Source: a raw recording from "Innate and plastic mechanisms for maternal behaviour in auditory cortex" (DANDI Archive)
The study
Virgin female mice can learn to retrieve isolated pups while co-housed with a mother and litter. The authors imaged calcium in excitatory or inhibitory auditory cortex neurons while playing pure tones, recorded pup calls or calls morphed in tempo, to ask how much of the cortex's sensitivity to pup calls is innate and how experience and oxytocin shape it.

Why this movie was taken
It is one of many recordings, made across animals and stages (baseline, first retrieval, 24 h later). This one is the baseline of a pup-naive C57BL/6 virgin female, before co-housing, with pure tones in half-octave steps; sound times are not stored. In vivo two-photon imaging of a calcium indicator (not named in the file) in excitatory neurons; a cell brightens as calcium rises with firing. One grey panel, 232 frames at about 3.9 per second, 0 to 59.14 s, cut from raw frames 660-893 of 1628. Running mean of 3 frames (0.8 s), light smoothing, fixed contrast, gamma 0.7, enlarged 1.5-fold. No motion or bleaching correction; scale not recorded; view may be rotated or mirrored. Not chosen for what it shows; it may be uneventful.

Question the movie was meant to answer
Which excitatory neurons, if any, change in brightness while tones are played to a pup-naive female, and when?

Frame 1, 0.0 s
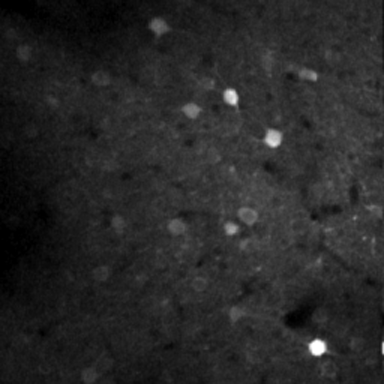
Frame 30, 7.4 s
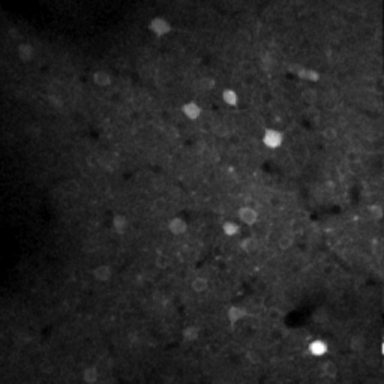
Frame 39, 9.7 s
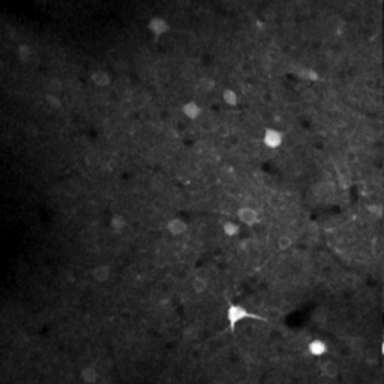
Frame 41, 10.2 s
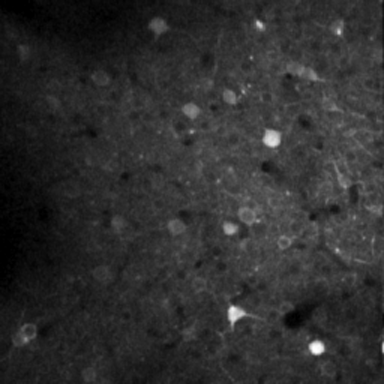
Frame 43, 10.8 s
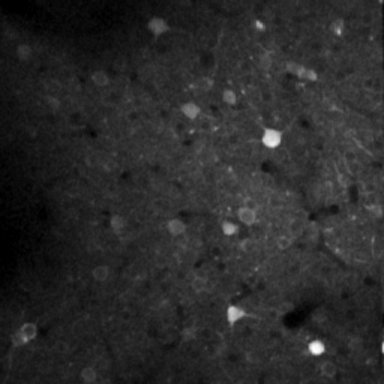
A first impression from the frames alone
The shared-response clock is exactly 20 frames, lands on raw-frame multiples of 20, and fits a nine-tone protocol. Seen: shared rises begin near movie frames 20-21, 40-41, 60-61, 100-101, 120-121, 140-141, 200-201 and 220-221. Derived: 5.12 s is 20 frames, and because the clip starts at raw frame 660 the onsets fall near raw 680, 700, 720, 760, 780, 800, 860 and 880. The whole recording of 1628 frames holds 81 such intervals plus 8 frames, and 81 is 9 x 9. Nine tones in half-octave steps span four octaves. Inference: nine tones may have been given nine times, one every 20 frames. The response pattern also agrees at nine steps for three pairs of grid times: 0 and 46 s (no or weak response), 5.1 and 51.2 s (response), 10.2 and 56.3 s (strong response). This suggests a fixed tone order and a way to recover the missing sound times. Eight of twelve grid times respond, so three matching pairs could still be chance.

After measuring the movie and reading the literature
Hidden sound timetable recovered from cortex brightness
In one mouse brain movie whose sound times were not stored, shared flashes fall on a 20-frame clock, and the two patterns that could be tested reappear nine steps later, which suggests, but does not prove, a fixed repeating order of nine tones.

Two decisive tests could not be run: folding all 1628 raw frames, and reading the stimulus log. The claim therefore covers one clip of one recording, with 1.3 presumed blocks.

The movie shows auditory cortex of a pup-naive mouse while half-octave tones were played at times that the file does not store. The first reader proposed a 20-frame clock and a nine-step repeat.

The clock is there. Neuropil and several cells brighten together at 8 of 11 testable grid times, with a fitted period of 20.010 +- 0.025 frames. Nearly two thirds of shared brightening falls in a fifth of the cycle, near raw multiples of 20. A test that leaves the period free is weaker (p=0.060). The quoted times are peaks; onsets come about two frames earlier. Much activity is off the clock, including large events at indices 68 and 89.

The repeat was tested with spatial patterns. Slot 10 matches slot 1 best and slot 11 matches slot 2 best, the top pairing of 210 (p=0.0013). A scan of all lags peaks at 180 frames (segment shuffle p=0.0025). It holds in 4 of 4 quadrants. Of 17 spots that respond in both blocks, all keep their preference in raw size and 14 after scaling. But slot 10's spots were almost as often on at slots 5 and 6 (7 of 11) as at slot 1 (8 of 11), and one strong cell fired at slot 10 alone.

Other movies give limited help. NV57 shows weak clock phase (p=0.034) and a weak repeat (p about 0.02, one pair; its own best lag is 190). NV54 shows no repeat, and its clock does not survive removal of moving frames. Three movies with other sounds show neither.

Could processing do this? A three-frame mean blurs onsets but cannot create correlation at 180 frames. Fixed contrast clips only the brightest cells, and the repeat holds in the dimmer blocks. The excerpt limits the number of pairs. The dark regions vary by up to about 5% with the cycle, with response-like timing, probably out-of-focus light.

Best explanation: frame-locked tones, one per 20 frames, probably in an unchanged nine-step order. Seen are the clock and two recurring maps; tone cause, nine frequencies and nine blocks are inferred. A reshuffled order with two lucky matches keeps about one chance in five.

The source paper could not be opened; its Methods may state the protocol. The nearest paper opened, PMC11097631, maps known tones in random order. The biology is ordinary tone-locked activity; the value is practical, making an unlabelled archive recording more usable.

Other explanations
1. Order reshuffled in each block, two lucky matches. For: random order is common (PMC11097631); NV54 shows no repeat. Against: p=0.0013 and 0.0025. About 0.2.
2. One generic population response of varying size. For: slots 2, 3 and 11 correlate 0.46-0.49; slots 5 and 6 recruit nearly as many of slot 10's spots (7 of 11) as slot 1 (8 of 11). Against: slot 10's best map match is slot 1 in 4 of 4 quadrants; 14 of 17 spots keep scaled preference. About 0.06.
3. Acquisition artefact with a 20-frame cycle. For: integer period; the two dark regions do vary with the cycle, up to about 5% above their mean, peaking at phase 2. Against: that timing follows the response and fits out-of-focus light (inference); cells respond selectively; no global response at slots 4, 8, 9. About 0.02.
4. Spontaneous rhythm or motion. Against: +-0.025-frame precision; shifts of 3 px or less in the main movie. Off-clock spontaneous activity does exist. About 0.02.

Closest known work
PMC11097631 (opened at matching passages), the nearest that I opened: two-photon tone mapping in mouse auditory cortex, 17 tones 4-64 kHz, randomly presented, 10 repetitions, tones known. Same: tone-evoked population maps. Different: order random and logged. Left as new here: only the recovery of timing and a probable order from the images of one unlabelled recording.
PMC8387235 (opened at matching passages): pure tones 7-79 kHz, pseudo-random, 0.5-1 Hz, for electrode recordings.
PMC5694557 (not opened; abstract): reconstructs tone sequences from human fMRI after mapping with known tones; closest in idea.
PMC7677212 (source) and PMC5191967: not available.

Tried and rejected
Frame-count arithmetic: rejected as evidence (1450 does not divide by 20 or 180; a tone-train file of 1620 also gives 81). Yes/no agreement at three pairs: replaced by spatial maps; the 0/9 pair dropped, as slot 0 has no baseline. Counts of rising blocks: did not single out period 20. Clock with free period: p=0.060. First component removed: 1/10 stays positive (0.31), 2/11 becomes negative (-0.25), probably because that component is largely the 2/11 pattern. NV54 clock: not robust to motion. NV57 grid-free scan: best lag 190, with 180 close behind (0.070 against 0.063). Same order across mice: not shown; NV21-NV57 profile correlation 0.21 at zero shift, 0.76 only at a selected shift. A strong cell near (191,107) fires at slot 10 with no like event at slot 1 (maps).

